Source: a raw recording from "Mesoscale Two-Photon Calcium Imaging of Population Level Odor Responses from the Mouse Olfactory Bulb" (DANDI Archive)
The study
The authors image glomeruli on the dorsal surface of both olfactory bulbs in awake, head-fixed mice and ask how odours are represented across the glomerular population, during an odour and after it ends.

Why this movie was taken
It is one trial of many, not chosen for what it shows. In this protocol four odours were each given 10 times for 5 s in blocks, 55 s between trials; this is methyl salicylate presentation no. 10. The male Thy1-GCaMP6f mouse has a chronic cranial window and stands on a running wheel; recorded wheel speed is near zero throughout (0 to 0.2, unit unknown). GCaMP6f brightens as calcium rises. Two-photon mesoscope, 920 nm; three strips stitched, black margins not scanned. Top: fluorescence. Bottom: smoothed dF/F against the pre-odour mean (dark grey no change, white a rise, black a fall; -24% to +79%). Pixels 5 µm, so about 2.5 mm across. Clip 0 to 59.72 s, 155 frames about 0.39 s apart, each averaging 6 raw frames; odour 9.8 to 14.9 s. No motion or bleaching correction; averaging hides faster changes, and the view may be rotated or mirrored.

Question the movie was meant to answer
Does glomerular-layer fluorescence change around the odour presentation, where, in which direction and with what timing?

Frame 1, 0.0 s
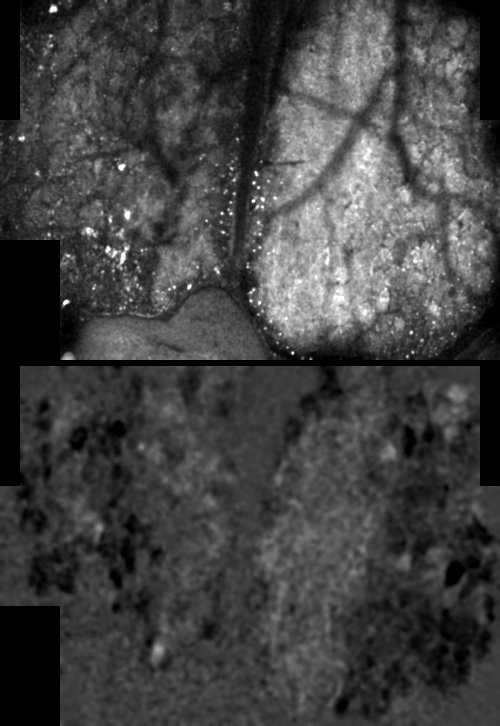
Two olfactory bulbs lie either side of the dark midline, crossed by blood vessels that appear dark because they lack GCaMP. In the mouse, sensory neurons expressing the same odorant receptor send axons to shared glomeruli, where they excite mitral and tufted cells while periglomerular and short-axon cells shape the output. Thy1-GCaMP6f is known to label mainly mitral and tufted cells, so the signal here probably comes largely from their dendritic tufts: the bulb's output, already shaped by inhibition, rather than receptor input alone. Methyl salicylate, on its tenth presentation, will test which glomeruli rise, which fall and whether changes outlast the odour.

No odour is present yet, but the bulb is not silent. Compact glomerulus-sized patches, mostly lateral in both bulbs, sit well below their own pre-odour mean, while a few neighbours and much of the brighter bulb's medial region sit slightly above it. These glomeruli must therefore be higher at other times before odour, perhaps through sniff-driven input, spontaneous activity or recovery from the previous trial; one frame cannot distinguish these, and tissue movement could add to it. The brighter resting signal in one bulb probably reflects expression, focal depth or window clarity, not necessarily greater activity.

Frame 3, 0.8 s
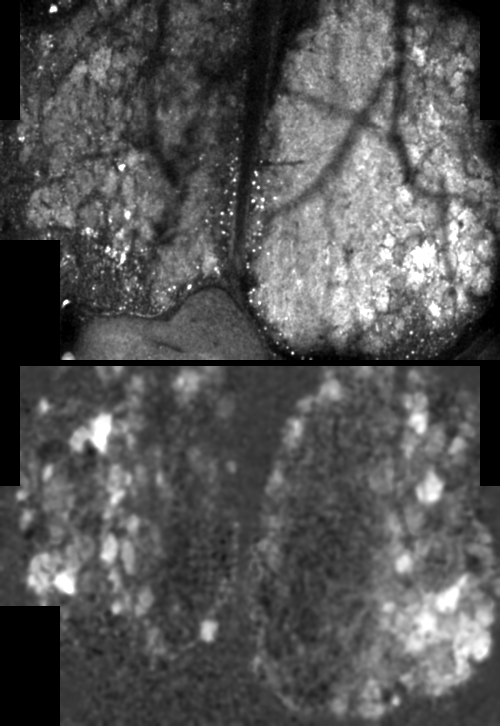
Many glomeruli in both bulbs fire together about 9 s before any odour arrives, so this is ongoing activity rather than a methyl salicylate response. At 0.4 s only a few glomeruli are above their mean and several lateral ones remain low. By 0.8 s lateral glomeruli on both sides brighten strongly, most densely in one lateral cluster of the brighter bulb, and a weaker row rises along that bulb's medial edge. Its broad medial interior changes little.

Several patches that began below baseline now rise, supporting the earlier idea that their pre-odour mean includes intermittent bursts. Near-synchrony across bulbs points to a shared drive, probably a sniff: in other work, airflow alone can activate some sensory neurons, and inhaled background odour would add input. Arousal-related feedback is another possibility; breathing is not shown. The rises are glomerulus-shaped and the tissue shifts sideways by less than 0.5 µm, so sideways motion cannot explain them; a small change of focus could still add to the thin rims at the bulb edges.

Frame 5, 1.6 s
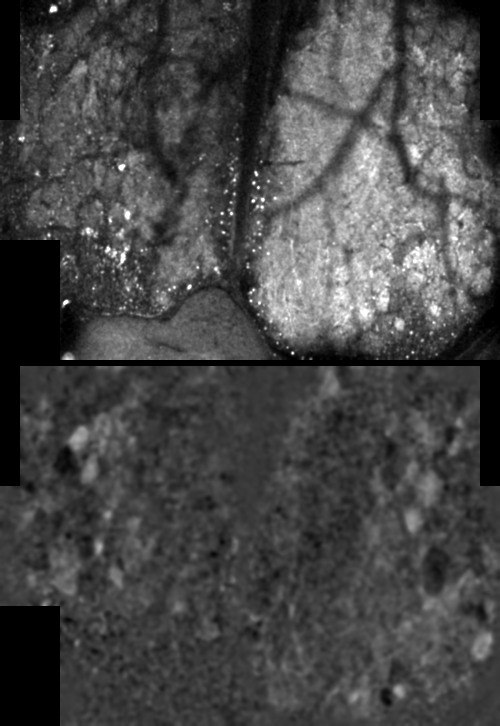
The shared burst ends here: most glomeruli in both bulbs are back near their pre-odour mean by 1.6 s, so the drive was brief, as a single sniff or short sniff bout would be. Decay is uneven. At 1.2 s the large lateral cluster of the brighter bulb is already shrinking to a core, while several more anterior lateral glomeruli and one on the medial edge stay high. By 1.6 s only scattered glomeruli remain modestly raised. GCaMP6f's own decay takes a few hundred milliseconds, so firing probably stopped earlier than the fluorescence suggests, and longer-lasting glomeruli may have received later or stronger input.

One lateral glomerulus in the brighter bulb does the opposite, darkening progressively while neighbours are active and remaining low after they fade. Inhibition through periglomerular or short-axon cells could do this, but so could loss of its tonic drive. These swings, without odour, set the background against which the methyl salicylate response must be judged.

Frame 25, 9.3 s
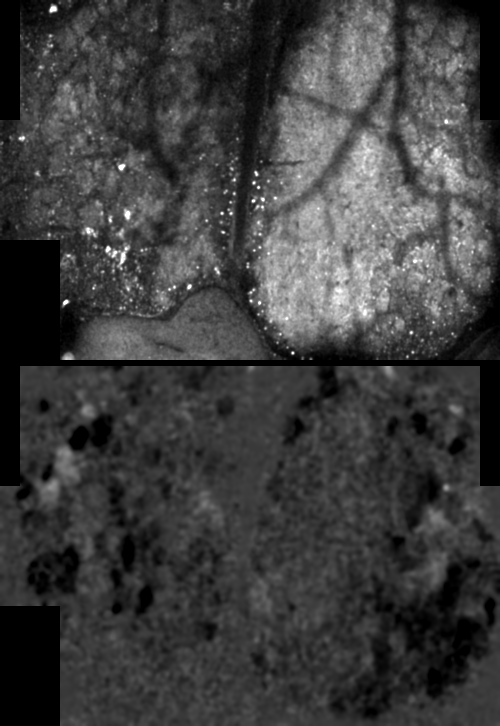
Before odour, the lateral glomeruli of both bulbs swing together between shared bursts and quiet gaps. After the first burst, a weaker one peaks in both bulbs at 3.1 s, giving way by 4.3 s to a trough in which the brighter bulb's large lateral cluster sits far below its mean. Another bilateral burst runs from 6.6 to 7.0 s, and the glomeruli are low again from 8.1 to 9.3 s. The lows support intermittent drive lifting the pre-odour mean; they need not mean active inhibition. Single sniffs should largely blur at this averaging, so bouts of faster or deeper sniffing are likelier: in other awake mice, sniff bursts raise fluorescence across the bulb even in clean air (PMC3610170).

Some glomeruli run in opposition. One small glomerulus within the cluster is high at 5.4 s and low at 6.6 s; another at the cluster's edge is modestly low at 1.6 s and high at 8.1 s. Lateral inhibition or a different sniff phase could explain this, though focal movement is not excluded. The interval ends in a trough, so a shared burst could be mistaken for a response to the coming odour.

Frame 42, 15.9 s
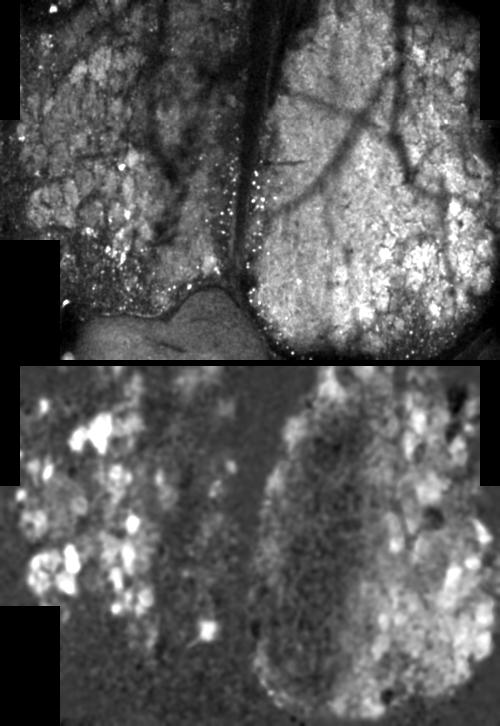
Methyl salicylate drives a sparse glomerular code, distinct from the shared bursts. By 10.1 s, within about 0.3 s of onset, several compact glomeruli light up in both bulbs, along the medial edges and at a few lateral sites; most of these reach full strength by 10.5 s and hold through 14.7 s. A second, mainly lateral group joins about 0.8 s later, and some of it builds through 11.6 s, perhaps because its sensory input is weaker or must overcome inhibition. About fifteen glomeruli respond, roughly as many lateral as medial, and they are largely not the ones that burst before odour. Their persistence and location rule out the single-burst mimic I warned about.

The bursting lateral population stays near its usual trough, so the odour does not clearly suppress it. One lateral glomerulus that looks strongly inhibited was already as low at 9.3 s.

The early group has lost more than half its signal by 15.1 s, soon after offset. A shared burst then begins at 15.5 s and peaks at 15.9 s. Renewed sniffing or arousal could drive it; release from inhibition is possible. Several slower lateral responders are still raised.

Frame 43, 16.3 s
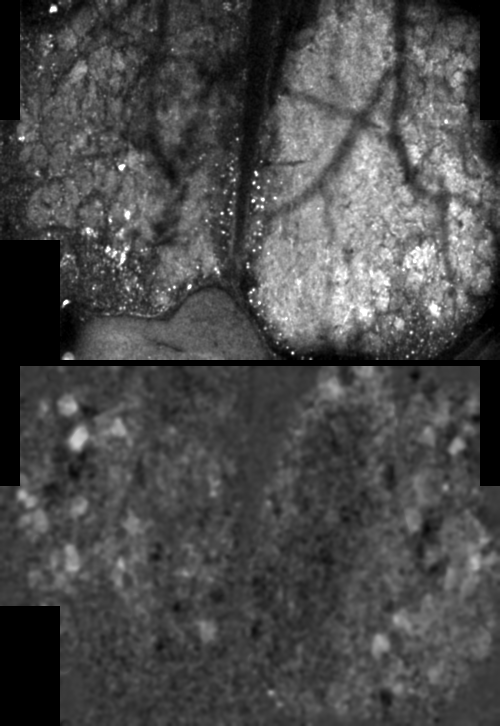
The broad post-odour burst falls by about two thirds within a single 0.4 s step: the lateral glomeruli of both bulbs drop from strong rises to only modestly above their pre-odour mean, and the weak rim along the brighter bulb's medial edge fades with them. This brevity weakens my suggestion of release from inhibition, which would probably outlast one frame, and favours a transient shared drive such as a sniff or arousal. The fall is faster than after the 0.8 s burst and about as quick as GCaMP6f can decay. The tissue barely shifts sideways, so movement explains little unless the focus changed briefly.

The collapse is not uniform. Several lateral glomeruli that responded to methyl salicylate are still raised about 1.4 s after offset, whereas the early medial responders are nearly back to baseline, so some odour-driven activity may be outlasting the stimulus. One anterior lateral glomerulus in the dimmer bulb brightens as its neighbours fade, whereas tissue beside a vessel in the brighter bulb drops from raised to below its mean, consistent with local inhibition or lost drive.

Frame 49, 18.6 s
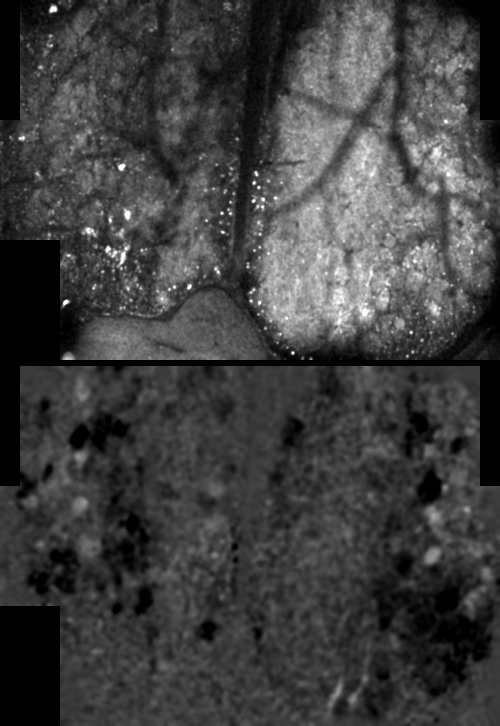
The lateral glomeruli of both bulbs fire one more shared burst, then fall silent together into a deep trough about 3.7 s after odour offset. The burst builds at 16.7 s, peaks at 17.1 s, about 1.2 s after the last one, and fades by 17.8 s. Its recurrence further supports a repeating shared drive, probably sniffing: other awake mice give sniff bursts just after odour onset and offset (PMC3610170).

The trough then deepens over the next second and includes the brighter bulb's large lateral cluster, which dims in the raw fluorescence too. Glomeruli that had just burst go darkest, as expected if quieter breathing removes their drive and calcium clears; active inhibition could add to this. Fine streaks and dark dots reflect a shift of under 1 µm, which cannot explain losses confined to glomeruli.

The silence exposes an odour after-effect. Lateral glomeruli that responded to methyl salicylate, at least one in each bulb, stay 20 to 25% above their mean beside silent neighbours, although most medial responders are near baseline. Lingering odour or sustained firing in those glomeruli could explain it.

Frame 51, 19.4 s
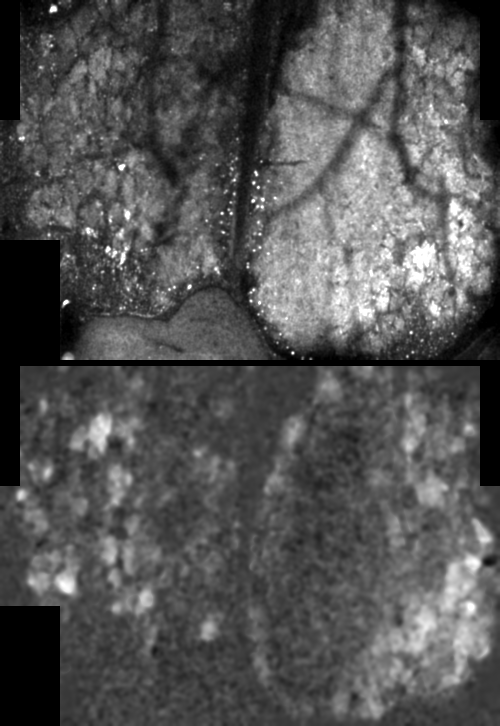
The lateral glomeruli of both bulbs swing from their deep trough to one of the strongest shared bursts so far, about 4.5 s after odour offset. They are still low at 19.0 s, then rise together by 19.4 s, and the large lateral cluster of the brighter bulb brightens clearly in the raw fluorescence too. Many of the glomeruli that were darkest are now raised, so the trough was not lasting odour-induced suppression. Quiet breathing ended by a sniff bout fits best, though an arousal-linked input could act similarly.

Several glomeruli run out of phase. Two anterior lateral ones in the brighter bulb light up alone at 19.0 s and fall back towards their mean once the others fire. An oval neighbour that responded to methyl salicylate stayed raised throughout the trough, about 4 s after offset, and drops by nearly half as the population bursts. Lateral inhibition from the newly active population could restrain all three, as could a different sniff phase, or simple decay of the oval glomerulus's odour-driven activity.

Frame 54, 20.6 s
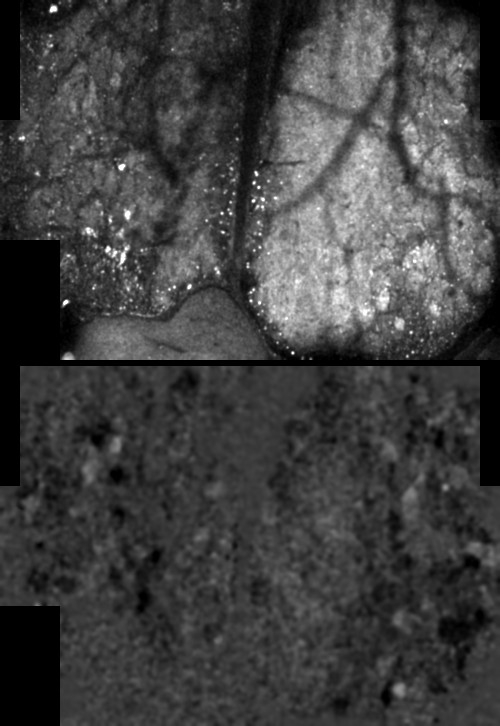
The shared burst lasts about two frames and then drains away, returning the lateral glomeruli of both bulbs to a trough by 20.6 s, about 5.7 s after odour offset. Activity stays strong at 19.8 s, is faint by 20.2 s, and then drops below the pre-odour mean in patches, deepest in part of the brighter bulb's large lateral cluster, which also dims in the raw fluorescence. With lows about 2 s apart, the swing again looks like a waxing and waning shared drive, probably alternating sniff bouts and quieter breathing.

The odour after-effect ends over the same period: the two lateral responders that had stayed clearly raised return to their pre-odour level by 20.2 to 20.6 s, a little over 5 s after offset.

Glomeruli do not all peak together. As the burst begins to wane at 19.8 s, a small glomerulus on the cluster's inner edge, which also responded to odour, becomes one of the brightest, suggesting later input or a different sniff phase. It is raised again at 20.6 s among dark neighbours. The brighter bulb's medial rim darkens while its interior lightens slightly, so a small focal shift may exaggerate this trough.

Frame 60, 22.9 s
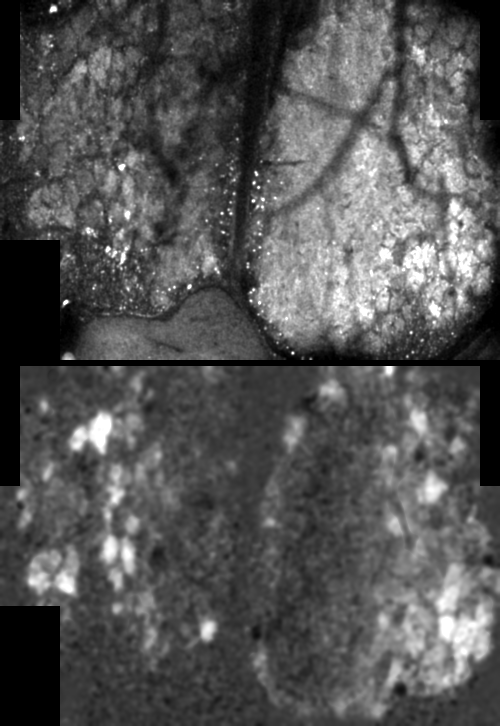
The lateral glomeruli of both bulbs go through their longest post-odour silence so far, then fire together in one of the strongest bursts, 8 s after offset. The trough is deepest at 21.3 s, eases only partly, and still holds at 22.5 s. By 22.9 s the same glomeruli are strongly raised, with the large lateral cluster of the brighter bulb and lateral groups in the dimmer one clearly brighter in raw fluorescence. So sudden a switch suits a strong breath or sniff bout after quiet breathing better than gradual recovery from inhibition, though arousal could contribute.

Burst peaks since odour have come 1.2, 2.3 and 3.5 s apart. Those before odour were 2.3 and 3.9 s apart, so the spacing is irregular rather than set by the odour. A small posterior medial glomerulus in the dimmer bulb also goes from dark to bright, showing that the drive reaches beyond lateral regions. One posterior glomerulus in the brighter bulb does the reverse, bright at 20.6 s and dark now, consistent with lateral inhibition or a different sniff phase. A small focal change may add to the medial rim.

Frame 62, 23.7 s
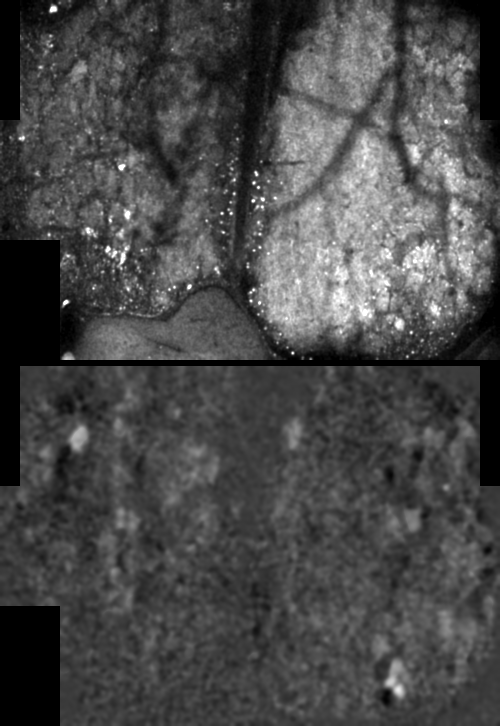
The shared burst drains from the lateral glomeruli of both bulbs within about 0.8 s, as expected if a brief sniff bout or arousal-linked drive ends and GCaMP6f clears. Most of the fall comes in the first 0.4 s. By 23.7 s the large lateral cluster of the brighter bulb is only faintly raised, close to its pre-odour mean rather than in a deep trough, so a burst need not be followed at once by strong suppression.

Decay is uneven. In the dimmer bulb, an anterior lateral glomerulus and part of the lateral row stay bright at 23.3 s while their neighbours fade, and the anterior one is still raised at 23.7 s, probably from stronger or later input. The posterior glomerulus of the brighter bulb that was dark at the burst's peak instead brightens as it ends, as it also did at 19.8 s. The tissue shifts sideways by well under 1 µm, too little to create this reversal, and the glomerulus had responded to methyl salicylate. It probably receives delayed input, or fires once inhibition from the bursting neighbours lifts.

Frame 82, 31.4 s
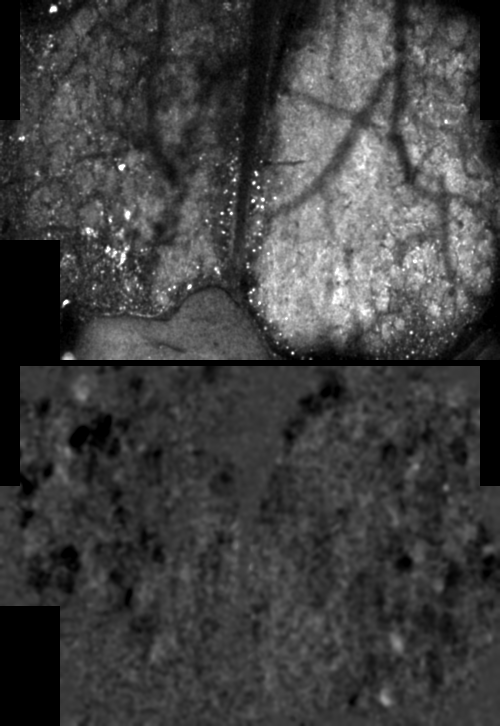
The lateral glomeruli of both bulbs fire once more and then go about 7 s without a shared burst. A moderate bilateral burst peaks at 24.4 s, 1.5 s after the last, and is gone by 24.8 s. It ends a cluster of five bursts within about 9 s of odour offset. Such clustering could mean more active sniffing or arousal after the odour, but one trial cannot show that the odour caused it.

From 24.8 to 31.4 s the lateral glomeruli stay mostly below their pre-odour mean. The lows are extensive at 26.4 and 27.5 s and still present at 30.2 s, and by 31.4 s the brighter bulb's large lateral cluster has partly recovered while groups in the dimmer bulb stay dark. Sparser or weaker sniff-linked drive, perhaps with falling arousal, would fit better than delayed inhibition, because the lows resemble the troughs before odour. Bleaching alone should not spare the medial interior.

The dimmer bulb's anterior lateral glomerulus that outlasted the earlier burst becomes one of its most persistently dark. In the brighter bulb, a far-lateral glomerulus brightens alone around 26.4 s and then fades, so some inputs remain independent. The odour's pattern does not return.

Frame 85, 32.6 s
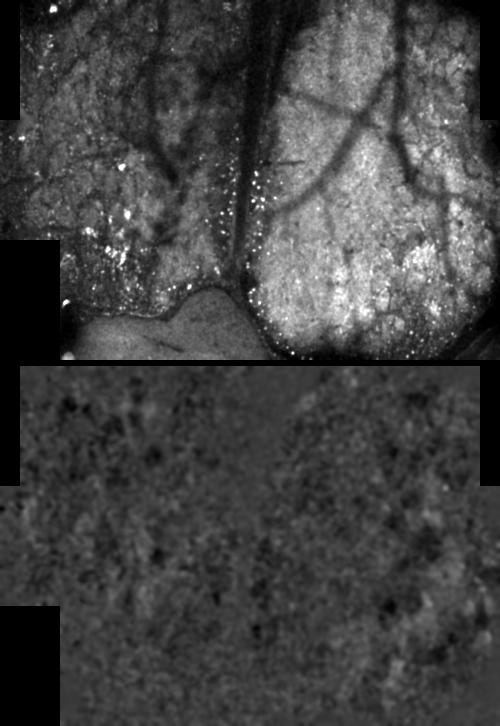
The lateral glomeruli of both bulbs fire another strong shared burst, about 17 s after methyl salicylate ended and 7.4 s after the previous one. It rises from the trough to its peak by 31.8 s, has mostly collapsed by 32.2 s and is near the pre-odour mean by 32.6 s, without a new deep trough. The dimmer bulb's anterior lateral cluster goes from among the darkest to among the brightest, which shows that its inputs had been quiet rather than lastingly suppressed. A strong breath or short sniff bout after quiet breathing would fit, though arousal could contribute.

The same glomeruli dominate as in the bursts before odour, so the population that fires together has changed little.

The drive also reaches a posterior medial glomerulus in the dimmer bulb, as at 22.9 s, and compact spots along the brighter bulb's anterior medial edge. Two lateral glomeruli in the brighter bulb stay dark among active neighbours, consistent with lateral inhibition or missing input.

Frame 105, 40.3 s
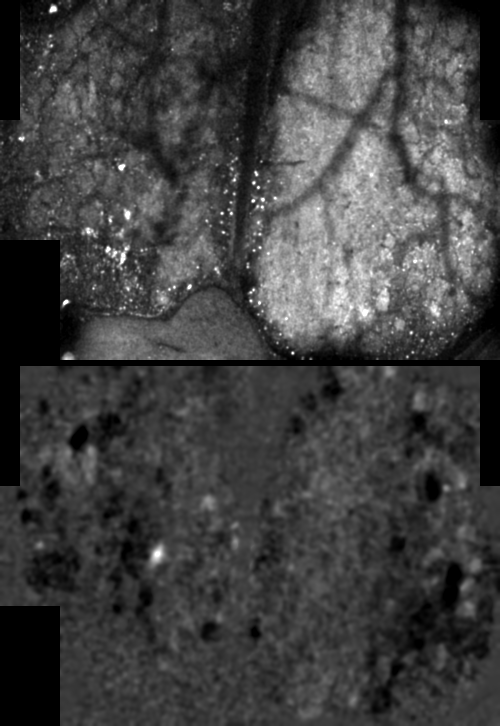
The lateral glomeruli of both bulbs fire another shared burst about 22 s after odour offset, then sink into a trough. A weak, patchy rise at 33.7 s is confined mainly to the brighter bulb's lateral glomeruli, and by 35.3 s activity is mixed. The bilateral burst begins at 36.5 s, peaks at 36.8 s and is gone by 37.6 s; lows spread through both bulbs by 39.2 s and persist at 40.3 s. Activity held for about three frames suits a sniff bout rather than a single breath, followed by weak drive. No other burst occurs in this interval.

The silence is selective. A small glomerulus-sized spot on the medial side of the dimmer bulb's lateral field flashes in a single frame at 40.3 s, becoming the brightest in the field while its neighbours are silent. It probably receives separate input, or has escaped inhibition from those neighbours. In the brighter bulb, the elongated dark patch lies along a vessel, so slight movement may deepen it. The odour's pattern does not return.

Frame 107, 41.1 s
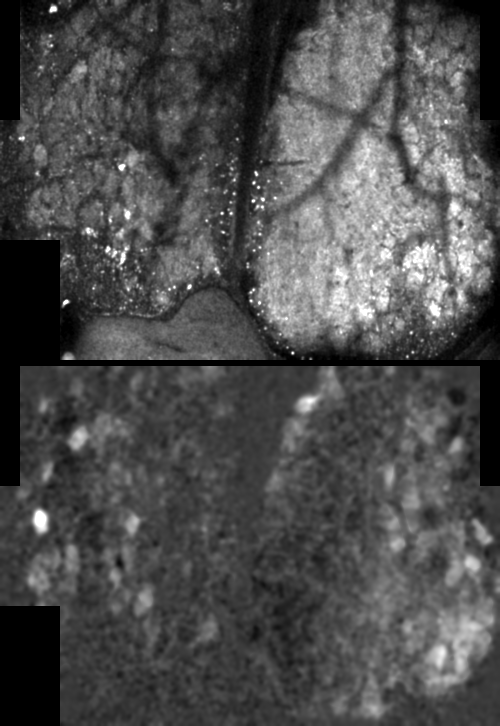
The lateral glomeruli of both bulbs switch from deep trough to shared burst within one step, about 26 s after methyl salicylate ended. Recruitment is staggered: by 40.7 s the brighter bulb's large lateral cluster is already raised, while the dimmer bulb's posterior lateral group is only back at its mean. By 41.1 s both have climbed further, and the dimmer bulb's anterior lateral glomerulus, which had been among the darkest, joins together with a far-lateral one that becomes the brightest. A sniff bout spanning both frames could produce this, with weaker or later-phase inputs reaching threshold after stronger ones, though arousal could also contribute.

The small glomerulus that flashed alone at 40.3 s loses most of its signal as the population starts to fire. It had risen with the population in earlier bursts, at 7.0, 17.1 and 19.4 s, so a brief independent input explains this better than inhibition by its neighbours. One anterior lateral glomerulus in the brighter bulb also darkens by 41.1 s.

The bright patch along that bulb's medial edge moves anteriorly while the interior dims slightly, so a small focal change may add to the rise there. It should not be read as the odour's medial pattern returning.

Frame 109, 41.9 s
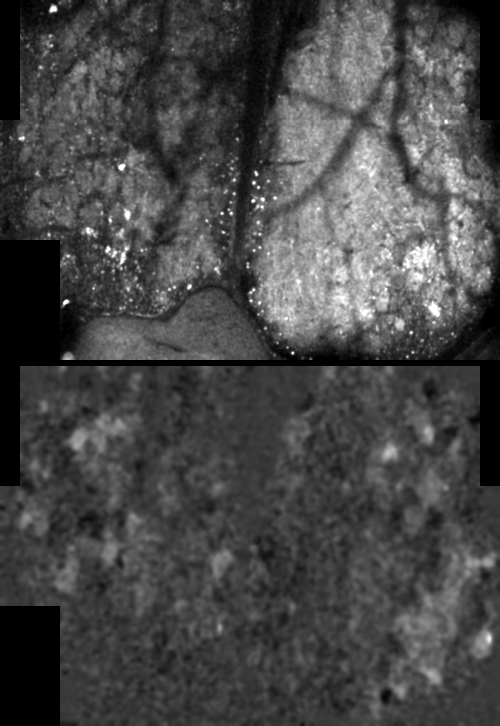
The shared burst recruits most of the lateral glomeruli of both bulbs before ending abruptly, about 27 s after methyl salicylate ended. Both bulbs peak together at 41.5 s; the brighter bulb's large cluster had begun to climb two frames earlier, so the stagger lies in recruitment rather than in the peak. By 41.9 s most have fallen to a modest rise. Activity building over about a second and then stopping fits a sniff bout better than a single breath, though arousal could contribute.

In the brighter bulb an elongated bright band follows a vessel that looks less distinct at 41.5 s and clear again at 41.9 s. The tissue does not shift sideways, and vessels tend to fill in whenever their surroundings burst, so light from active neighbours probably accounts for much of it; a brief focal change could add. The dimmer bulb's discrete glomeruli are harder to explain this way.

A few glomeruli outlast the burst, including one at the large cluster's lateral edge and one anterior lateral one in the same bulb, perhaps from later or stronger input.

